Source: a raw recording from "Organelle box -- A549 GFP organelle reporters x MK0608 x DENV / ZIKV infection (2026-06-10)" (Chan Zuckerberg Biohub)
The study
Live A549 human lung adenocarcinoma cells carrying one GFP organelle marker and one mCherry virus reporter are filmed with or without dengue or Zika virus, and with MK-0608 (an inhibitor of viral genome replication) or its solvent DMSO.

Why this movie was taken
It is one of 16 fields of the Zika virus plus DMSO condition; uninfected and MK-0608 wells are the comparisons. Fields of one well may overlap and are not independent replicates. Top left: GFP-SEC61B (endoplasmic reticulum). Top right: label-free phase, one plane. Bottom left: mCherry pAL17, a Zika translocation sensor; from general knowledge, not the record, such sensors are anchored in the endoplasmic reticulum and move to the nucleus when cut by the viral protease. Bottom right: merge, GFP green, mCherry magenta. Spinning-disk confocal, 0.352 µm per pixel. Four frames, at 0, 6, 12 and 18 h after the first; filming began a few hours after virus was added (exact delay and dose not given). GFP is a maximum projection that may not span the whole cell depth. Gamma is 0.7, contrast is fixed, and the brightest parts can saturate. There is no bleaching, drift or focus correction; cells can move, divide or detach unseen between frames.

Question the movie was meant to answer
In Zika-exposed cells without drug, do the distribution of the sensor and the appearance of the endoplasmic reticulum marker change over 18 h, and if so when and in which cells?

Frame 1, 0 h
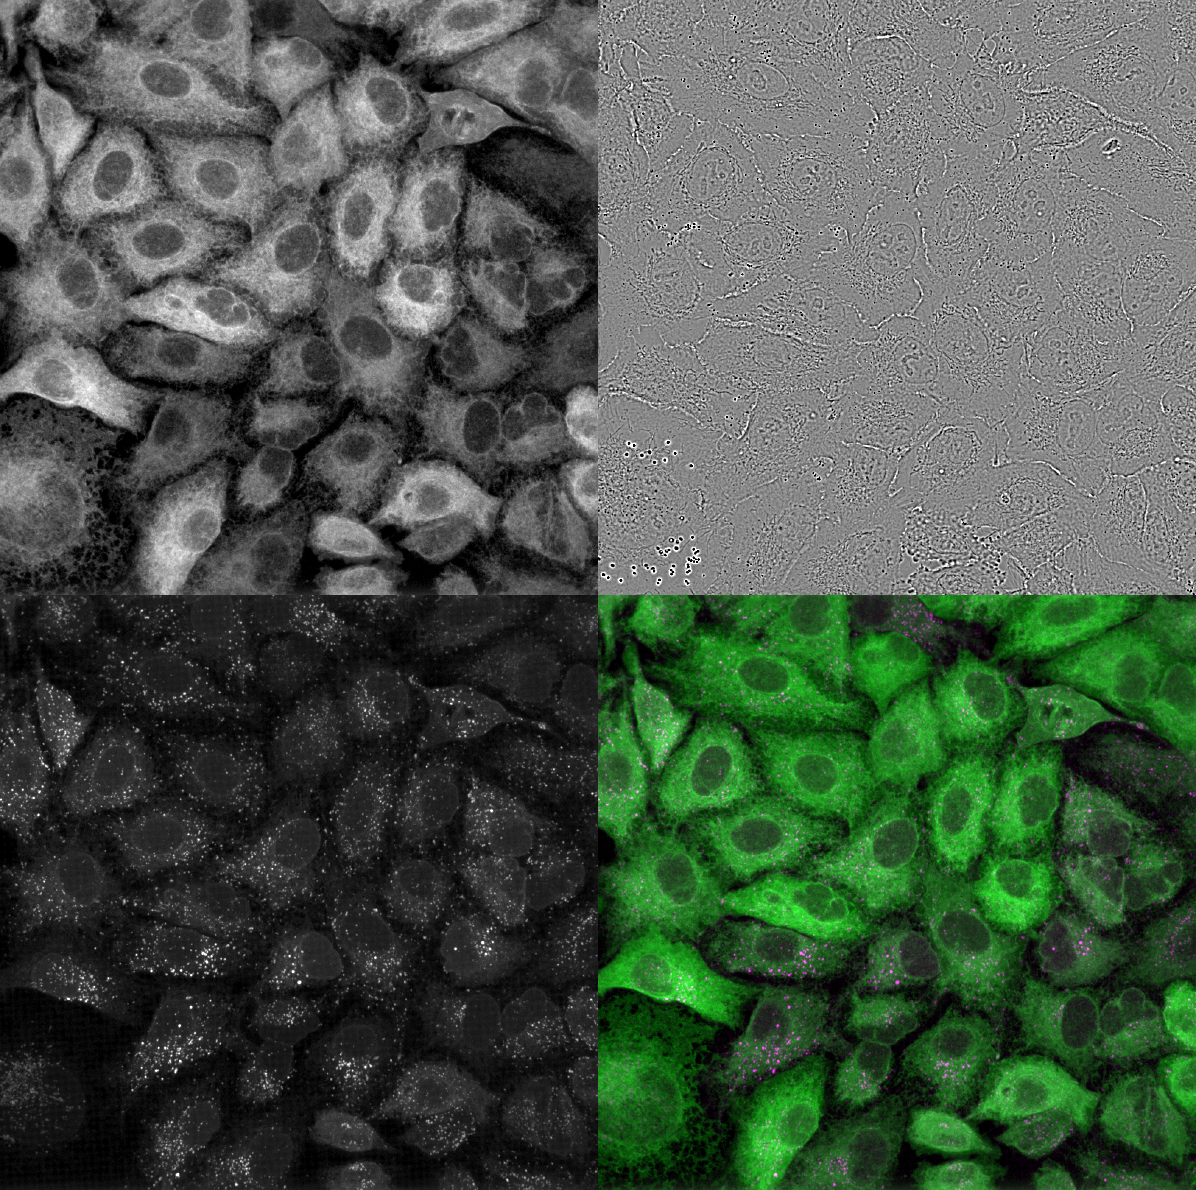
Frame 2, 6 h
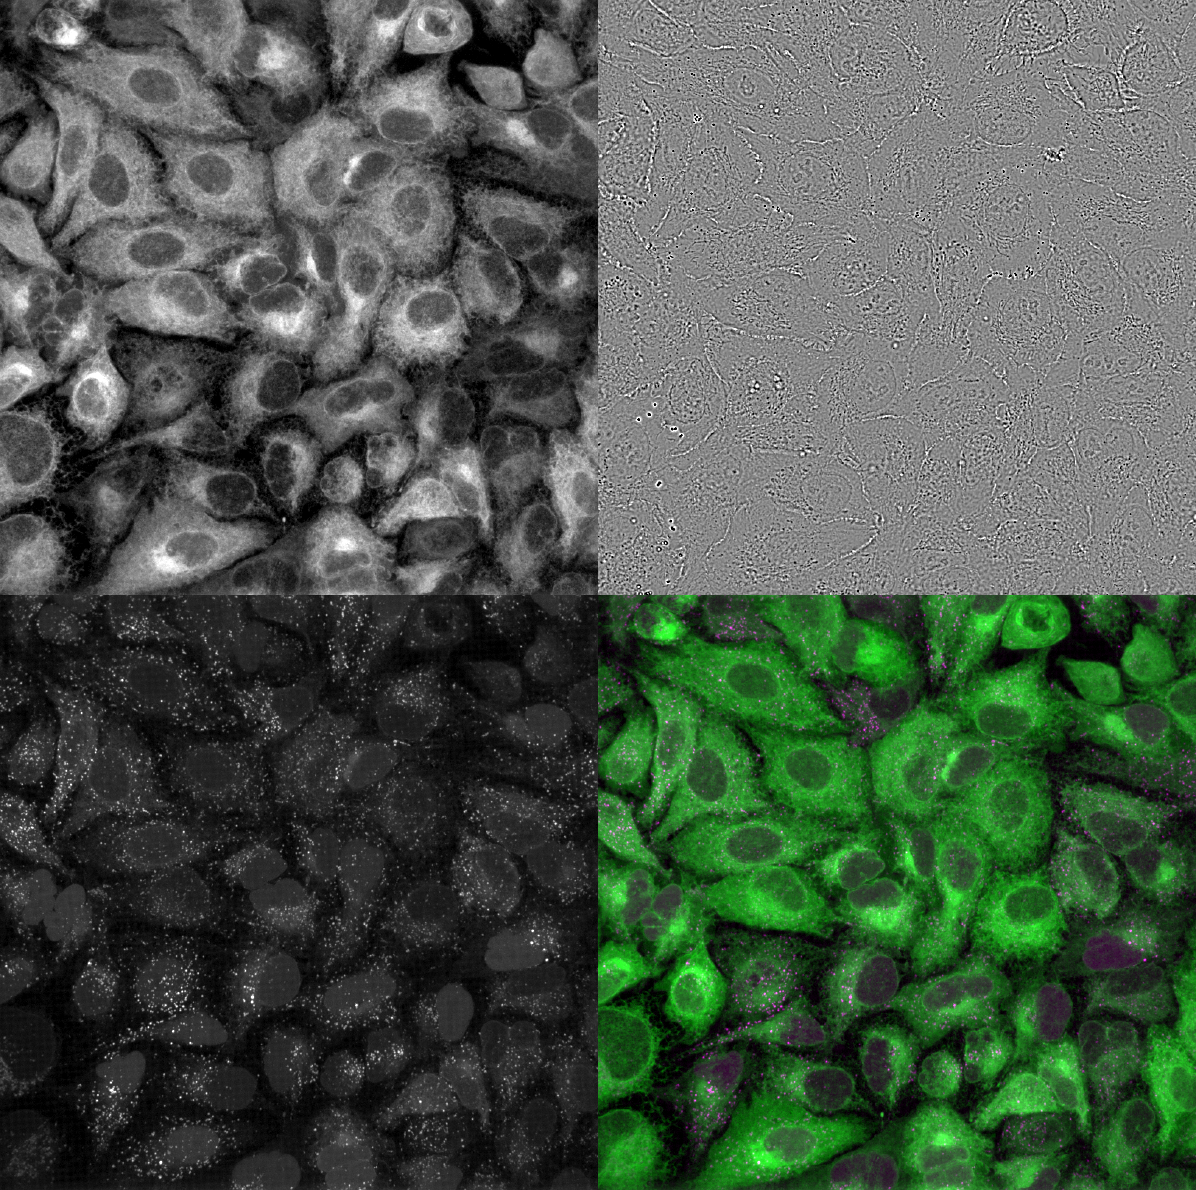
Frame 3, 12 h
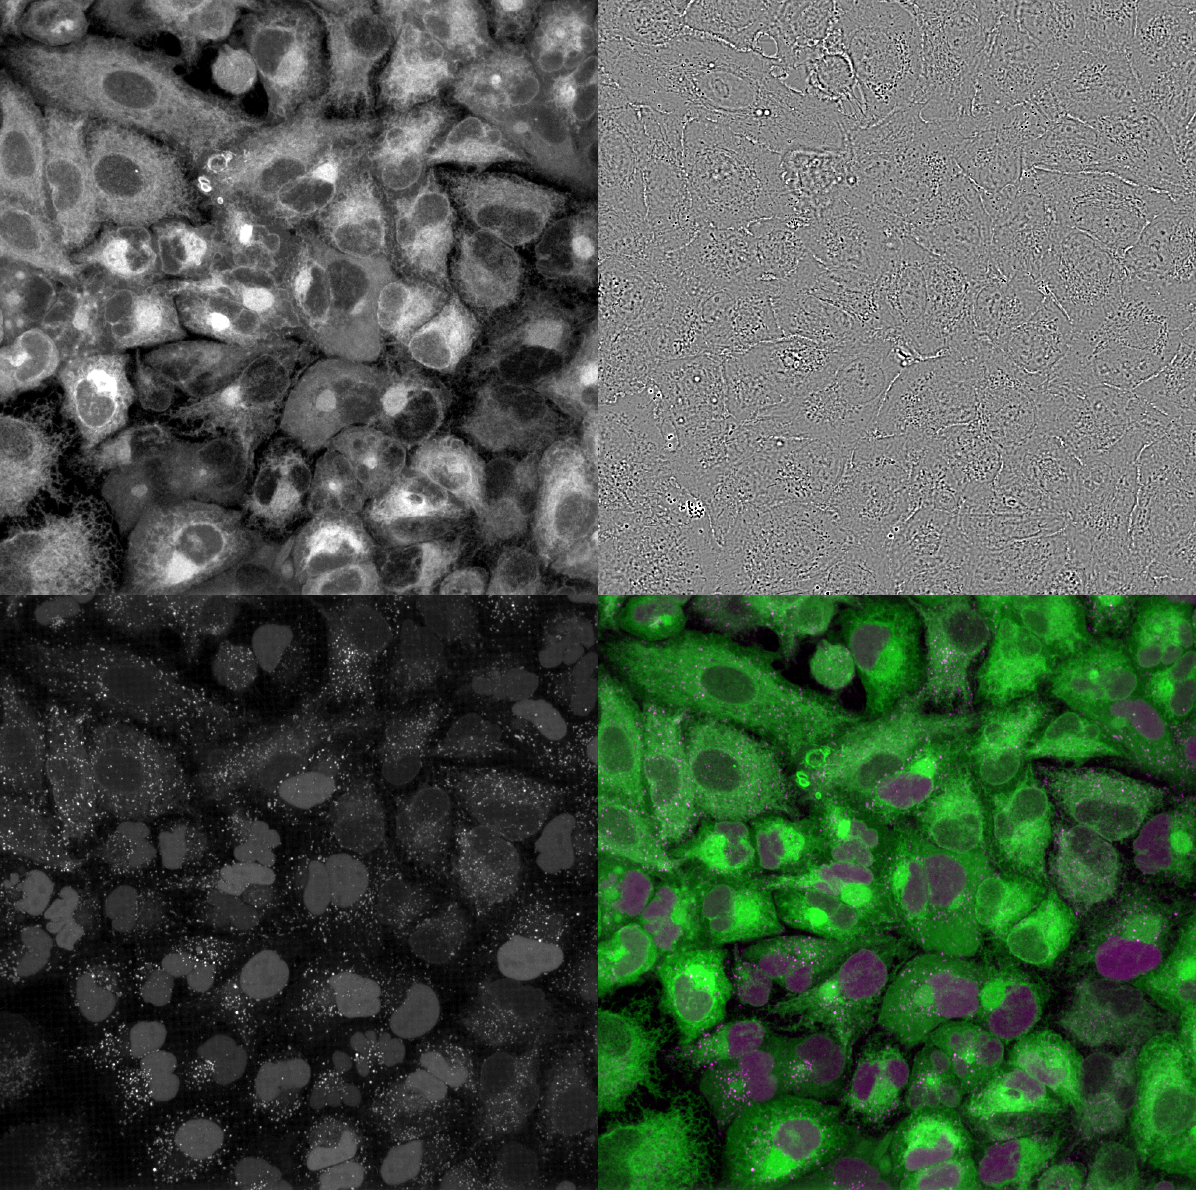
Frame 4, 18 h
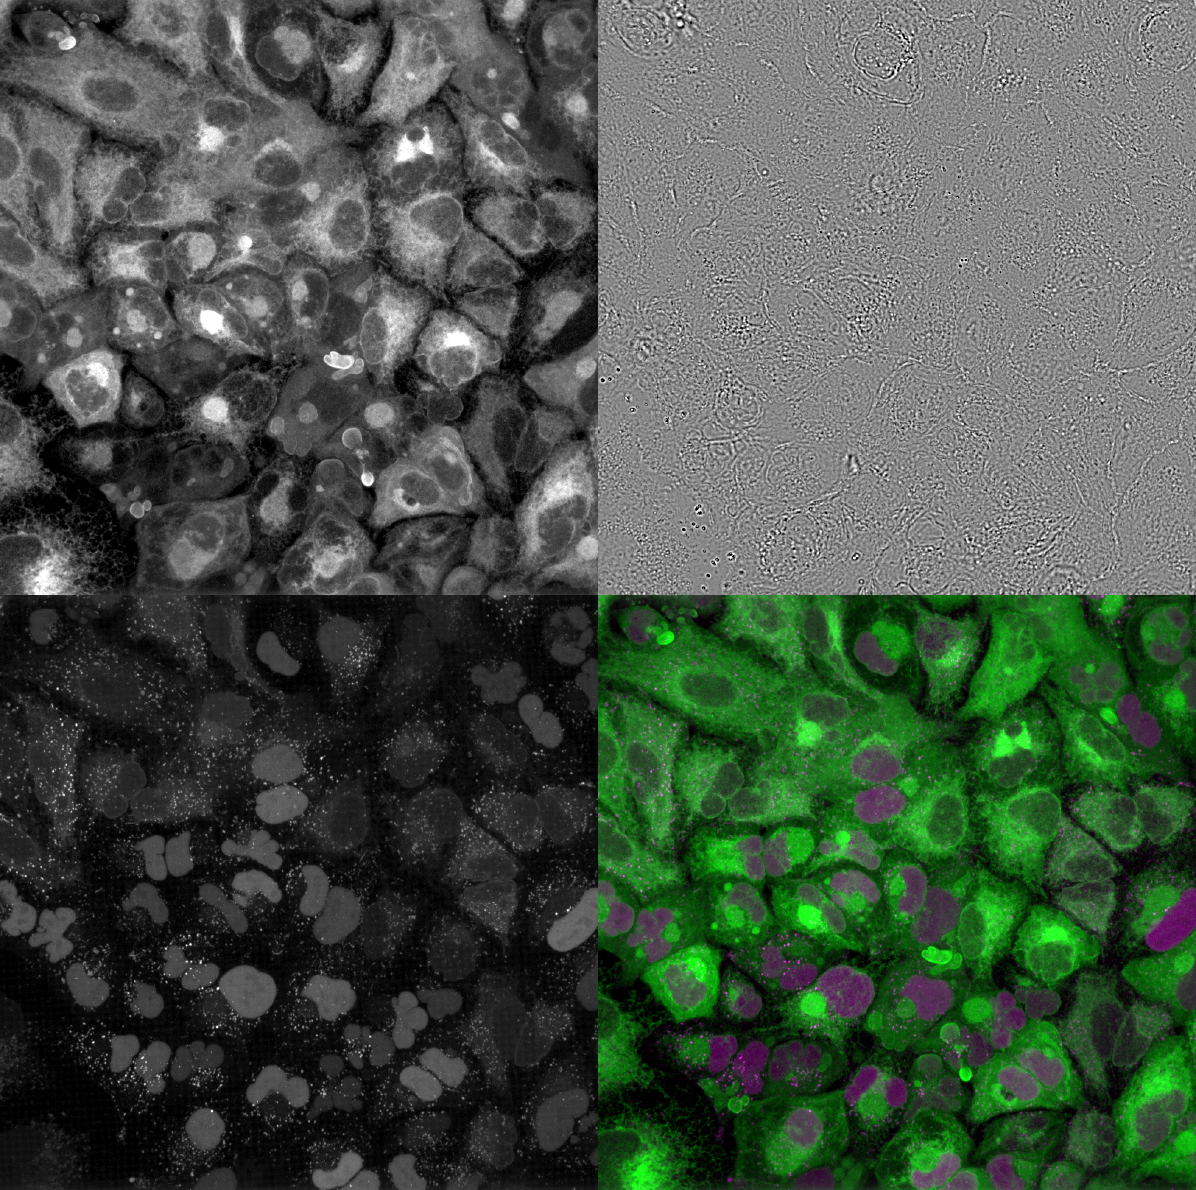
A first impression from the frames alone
Some responding cells lose the ER mesh and show smooth SEC61B haze around a small round mass. In these cells SEC61B signal is even and almost textureless, the dark nucleus is poorly outlined, and only a small round body stands out. Most other responding cells keep a granular or reticular periphery beside a bright mass. The notes describe condensation but not this state. Nearby nuclei carry strong sensor, so it may be a late stage. Inference: the tubular network may have turned into sheets or fine vesicles, or a GFP-containing fragment may have been released and entered the nucleus. If the GFP is soluble, SEC61B would no longer report membrane in these cells. Thinning, rounding or membrane lying over the nucleus could look the same in a projection.

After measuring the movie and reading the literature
Smooth ER signal around a compact body
Late in Zika-exposed cultures some lung cells show an even haze of the endoplasmic reticulum marker around one small bright ball, with a nucleus that stays dark, but smooth-looking cells also occur without virus and the flattened image could itself hide an intact mesh.

What would settle this cannot be run: only maximum projections exist, with no z-slices, FRAP, second ER marker or viability dye. One test that could be run came out against the finding. Smooth SEC61B area is not larger with virus; at 18 h it is 0.4-1.3% in four Zika fields and 3.3% in both the uninfected and the MK-0608 field. An automatic count of bodies with haze did not separate conditions either.

The cells themselves are real. At 12 and 18 h the central cell, and at 12 h two dim lower-left cells and others, show an even grey around one small bright ball. Fine-scale variation was below 0.09 in 12 of 14 hand-picked observations, against 4 of 13 textured ones, at similar mean GFP; 7 of 14 lie below every textured pick. Picking was not blind and the central cell counts twice. Sharp sensor puncta and textured neighbours argue against gross defocus. The upper-centre area is a weaker example.

By eye the state recurs in three other fields of this well; measurement supports two, C4_2 (3 of 3 picks) and C4_5 (2 of 3), not C4_0 (0 of 1). The full combination was not seen by eye in the one uninfected and one drug-treated field. Compact bodies were 59-76 per Zika field at 18 h, against 22 and 6, but the detector also found 10-29 at 0 h in Zika fields and 19 in the uninfected one.

The first reader's ideas part ways. Nuclear entry of a fragment is disfavoured: nuclear GFP was 0.22-0.65 of cytoplasmic in 13 of 14 picks, and projection can only raise that. A link to strong sensor is unresolved: 8 of 14 smooth picks exceed 0.12 against 1 of 13 textured (p=0.027), yet three C4_2 observations have almost none and 220 nuclei gave no correlation. Fine vesicles or dense membrane are the leading account at about 45%, with thickening and projection close behind at 33% and a cytosolic uninserted fusion at 12%. No cell was followed from mesh to haze, so a late stage is inference.

No paper accompanies the data. The nearest I opened, PMC10754076, reports Zika gathering ER into perinuclear compartments; PMC11938384 reports mesh loss and vesiculation in dying A549 without virus. What is left as new is the smooth, nucleus-excluded remainder around the ball, in a few cells of one well. The practical value is a caution: look at single slices before reading ER structure in such cells.

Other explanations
1. Thickness, overlap and projection: an intact mesh blurred by stacking in rounding, thick or crowded cells, about 33%. For: only maximum projections are available; smooth area rises with time in uninfected and drug-treated fields too; low-texture patches there; an uninfected dim cell at 0.035-0.040. Against: brightness-matched infected neighbours keep mesh and, by eye, the haze fills to the edge with no reticular fringe and no bright nuclear rim.
2. Soluble GFP-SEC61B fusion in the cytosol, uninserted or extracted, about 12%. For: even haze; in one cell (central, 18 h) GFP at two of three points in a scalloped margin (0.177, 0.194) matches cytoplasm (0.164), third 0.100. Against: nuclei stay dark, though a chaperone-bound fusion could be excluded. Untested (FRAP).
3. Small GFP fragment entering the nucleus, about 5%. Against: ratio at or below 0.65 in 13 of 14 picks, and projection can only raise it. The 0.90 pick was not smooth.
4. Defocus, compression, saturation or noise, about 5%. Against: sharp puncta, textured neighbours, similar mean GFP.

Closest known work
Nearest opened: PMC10754076 (passages), live super-resolution of Zika-infected cells; ER clusters merge into perinuclear main replication compartments holding about 50% of the ER. Same: compact ER body. Differs: reporter RR-mNeonGreen; passages read do not describe haze in the remaining ER.
PMC7708840 (passages): Zika, SEC61B-GFP and luminal GFP, fixed U87, 48 h, 3D STED; dense central tubular matrix. Differs: peripheral tubules described, no smooth cells in passages read.
PMC13288479 (passages): West Nile and Zika in A549; asymmetric ER-containing aggresome (calnexin images for West Nile). Differs: fixed; haze not in passages read.
PMC11938384 (passages): dying A549 given alpha1-oleate; peripheral ER loss, vesiculation, perinuclear collapse. Closest for mesh loss. Differs: no virus, minutes not hours, periphery ER-depleted rather than filled.
PMC9640912 (passages): live dengue ER reporter; state not in passages read.
PMC2668765 (listing only): ER fission in neurons. PMC3884127 (listing only): calcium-calmodulin inhibits tail-anchored insertion.
Left as new, if real: smooth SEC61B remainder with a dark nucleus around a compact body in live Zika-exposed A549.

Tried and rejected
Texture as an infection-specific readout: came out against, area larger in both control fields. Lag covariance: did not isolate the visible upper-right cell. Nuclear-ring texture against sensor: no correlation, confounded by brightness. Body-plus-haze detector: haze does not separate conditions, bodies do at 18 h but with false positives at 0 h. Textured-cell nucleus/cytoplasm ratios and the textured edge profile discarded as misplaced points. Not run: blind per-cell count, same-cell tracking from mesh to haze, uninfected MK-0608, second fields of each control. Cannot be run here: z-slices, FRAP, viability, second marker.

